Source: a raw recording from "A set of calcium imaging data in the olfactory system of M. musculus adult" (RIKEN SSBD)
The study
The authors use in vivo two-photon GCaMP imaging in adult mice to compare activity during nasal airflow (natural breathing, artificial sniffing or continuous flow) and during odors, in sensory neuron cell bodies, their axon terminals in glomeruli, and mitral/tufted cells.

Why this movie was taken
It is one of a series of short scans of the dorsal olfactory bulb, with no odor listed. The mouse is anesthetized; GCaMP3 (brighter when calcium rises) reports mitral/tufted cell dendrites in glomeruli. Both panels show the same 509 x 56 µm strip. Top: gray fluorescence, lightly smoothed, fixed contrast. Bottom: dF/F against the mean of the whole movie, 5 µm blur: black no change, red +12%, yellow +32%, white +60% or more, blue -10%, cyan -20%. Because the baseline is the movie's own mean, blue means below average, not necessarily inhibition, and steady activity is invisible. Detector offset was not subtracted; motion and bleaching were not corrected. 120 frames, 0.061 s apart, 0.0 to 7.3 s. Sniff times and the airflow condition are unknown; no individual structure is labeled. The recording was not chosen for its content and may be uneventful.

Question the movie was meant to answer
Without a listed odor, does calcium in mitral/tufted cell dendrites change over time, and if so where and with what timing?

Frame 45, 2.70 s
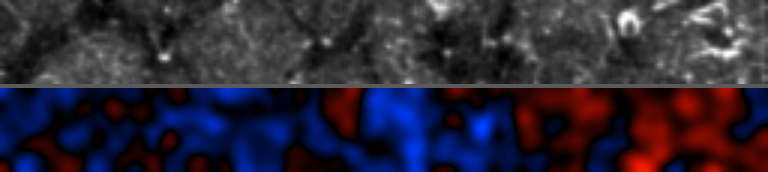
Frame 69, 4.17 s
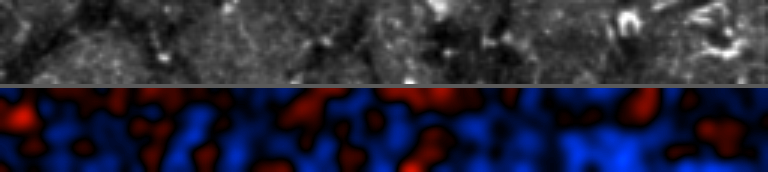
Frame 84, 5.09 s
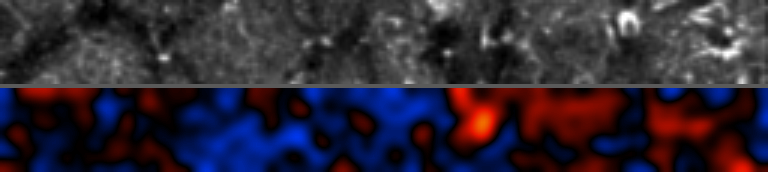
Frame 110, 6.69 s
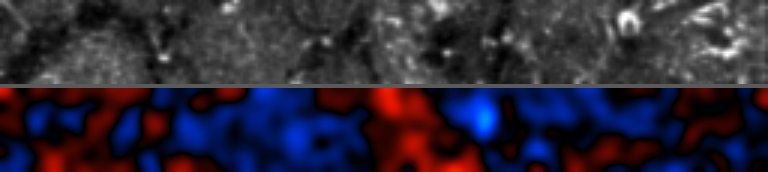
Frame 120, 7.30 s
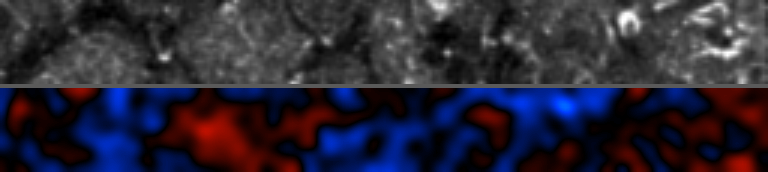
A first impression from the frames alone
A glomerulus that skips most cycles but fires late in the cycle when it responds. Seen: the large rounded domain fills to its outline while most neighbours are at or below their means at 2.09 and 3.06-3.13 s, and again at 7.18-7.30 s as the mottled domain falls. The notes' times put these rises about 0.13, 0.12 and 0.07 s after the fine-neuropil peaks at 1.96, 2.94 and 7.11 s, although its average modulation at 2.9 Hz is under 1%. Known: glomerular outputs follow inhalation with different latencies. Inference: its tufts may receive subthreshold or inhibited input on most breaths and cross threshold only on some, at a preferred late phase. That is all-or-none cycle skipping, not weak graded following. A smaller rise at 2.33-2.39 s is nearly in phase with the fine neuropil, so the late phase is not strict. With few events, chance alignment is possible.

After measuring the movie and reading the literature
One glomerulus flashes on 3 of 21 cycles
In an anesthetized mouse with no listed odor, one ball of smell-pathway nerve branches (a glomerulus) brightened abruptly on about 3 of 21 cycles of a rhythm that two neighbours followed steadily, and three flashes are too few to show whether they are tied to a late moment of the cycle.

The test that the late-firing claim needs, many events against recorded respiration, cannot be run. With three events the available test falls just short (p 0.053), so the claim is undecided.

Neurons that send smell information out of the bulb gather their dendrites in ball-like glomeruli. In this odor-free scan two neighbouring territories brighten about 2.9 times a second, presumably with breathing. The large round domain shows no such steady response: 0.34%, p 0.40, although an added 1% rhythm would be found.

Instead it brightens abruptly on 3 of 21 cycles, at 2.09, 3.07 and 7.18 s. The two later events fill the domain, rise 13-18% in every ROI version, and stand far above split-half noise; the first is smaller and patchier. Motion is at most 0.2 display pixels. The far-end domain and fine neuropil fall at each event, but not every neighbour does: at 3.07 s a small round domain rises 2.9%. Calcium bursts in mitral/tufted dendrites are the simplest reading; how many cells join is unresolved.

All three tops lie 101-146 degrees after the neighbours' peak, where one frame is 65 degrees. The two largest alone give p 0.018, but were picked after being seen. Splitting the domain gives p 0.15 and 0.39, and lower thresholds add events from -5 to +146 degrees. A whole-trace test shows no preference (p 0.51), but it had no power for three planted events, so I do not count it. Clear amplitude separation exists for 2 of 21 cycles only, which does not establish all-or-none firing. Subthreshold input and inhibition were not measured.

Sparse domain-wide transients recur in 2 of 3 other movies, in other glomeruli. The one in movie 05 is locked on a subset of cycles, yet graded. The one in movie 82 gives p 0.89 by events and 0.076 by peaks. Movie 39 has a variable domain that is locked late, at +100 degrees, and this movie's mottled domain is irregular but locked too. These cases count against assuming that an irregular glomerulus is independent of breathing.

The nearest paper that I opened reports significant baseline sniff-locking in 67.5% of tufted but only 17.8% of mitral cells in anesthetized mice. What remains new is a single-event view of one tuft domain. I could not read the source paper.

My verdict: a sparsely bursting glomerulus, about 90% as description; independence from the rhythm about 55%, late-phase release about 30%. The last event is cut off by the end of the movie, so its phase is the least certain.

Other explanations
1. Late-phase threshold crossing on some breaths (first reader): about 0.3. For: tops at +101 to +146 degrees; locked intermittent domain in movie 05. Against: p 0.053 for three events, 0.15 and 0.39 in ROI halves, amplitudes continuous apart from 2 cycles. Subthreshold input and inhibition were not measured.
2. Rhythm-independent bursts aligned by chance: about 0.55. For and against as in the best explanation; the whole-trace test does not support it because it had no power for 3 events.
3. Motion or focus change: below 0.03 for the events (shift at most 0.2 display pixels, far-end domain and fine neuropil fall). The slow dip at 4-6 s could be axial drift; not testable.
4. Photon noise: below 0.01 for the two large events; the 2.09 s event is weaker but above the 3 s.d. threshold in only 2 of 7 ROI versions.
5. Spill from neighbours: plausible for small rises at 1.29 and 2.33 s; unlikely for 3.07 and 7.18 s, which survive regression of gap and neighbours, although a small round domain also rose 2.9% at 3.07 s.
6. A few cells rather than the whole tuft: not resolvable.

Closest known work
Nearest: PMC7378796 (opened, passages). Two-photon GCaMP6f in anesthetized mice: 67.5% of tufted and 17.8% of mitral cells significantly sniff-locked at baseline; mitral peak times broad. Same: locked and unlocked output without odor. Differs: cell bodies, sniff-triggered averages. Left as new: single-event calcium in a tuft domain active on 3 of 21 cycles, beside steadily rhythmic ones.
PMC6597857 (opened, passages): diverse inhalation latencies; clean-air responses in 9.5% of superficial tufted cells (22/231) and 0 of 89 mitral cells. Differs: 0.25 Hz artificial inhalation, averaged.
PMC4254087 (opened, passages): rat mitral bursts over 100 s, entrained by respiration, asynchronous between neighbours. Differs: single units, far longer bursts. Its entrainment within bursts counts against independence.
PMC3166066 (opened, passages): rat spontaneous spiking survives nerve block, but 67% of units with respiration recorded were synchronized to it. Evidence both ways.
PMC3610170 (opened, passages): population calcium follows respiration without odor; no skipping domain in the passages read.
PMC5179112 (not opened, abstract): respiration gates mitral/tufted responses.

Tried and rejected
Motion, repeated frames, spill and noise as the source of the large events. ICA with an automatic threshold missed visibly active domains, so its nulls are not used. My first report used the whole-trace rise test against phase locking; planting locked events showed zero power for 3 events, so that argument is withdrawn. Circular-shift p values have a floor for rhythmic traces, so permutation values are used. Row-resolved traces did not sharpen the phase.
Display and processing: the own-mean baseline can make neighbours look blue, but the gray panel gives the same trace; blur and ROI averaging cannot create a one-frame rise, but can merge a few cells into a filled domain. Frame averaging limits phase to about 65 degrees. The movie ends two frames after the 7.18 s top, so that event is cut off and its filtered phase may suffer an edge effect. Event times came from inspection before testing.
Literature searches found no direct match.

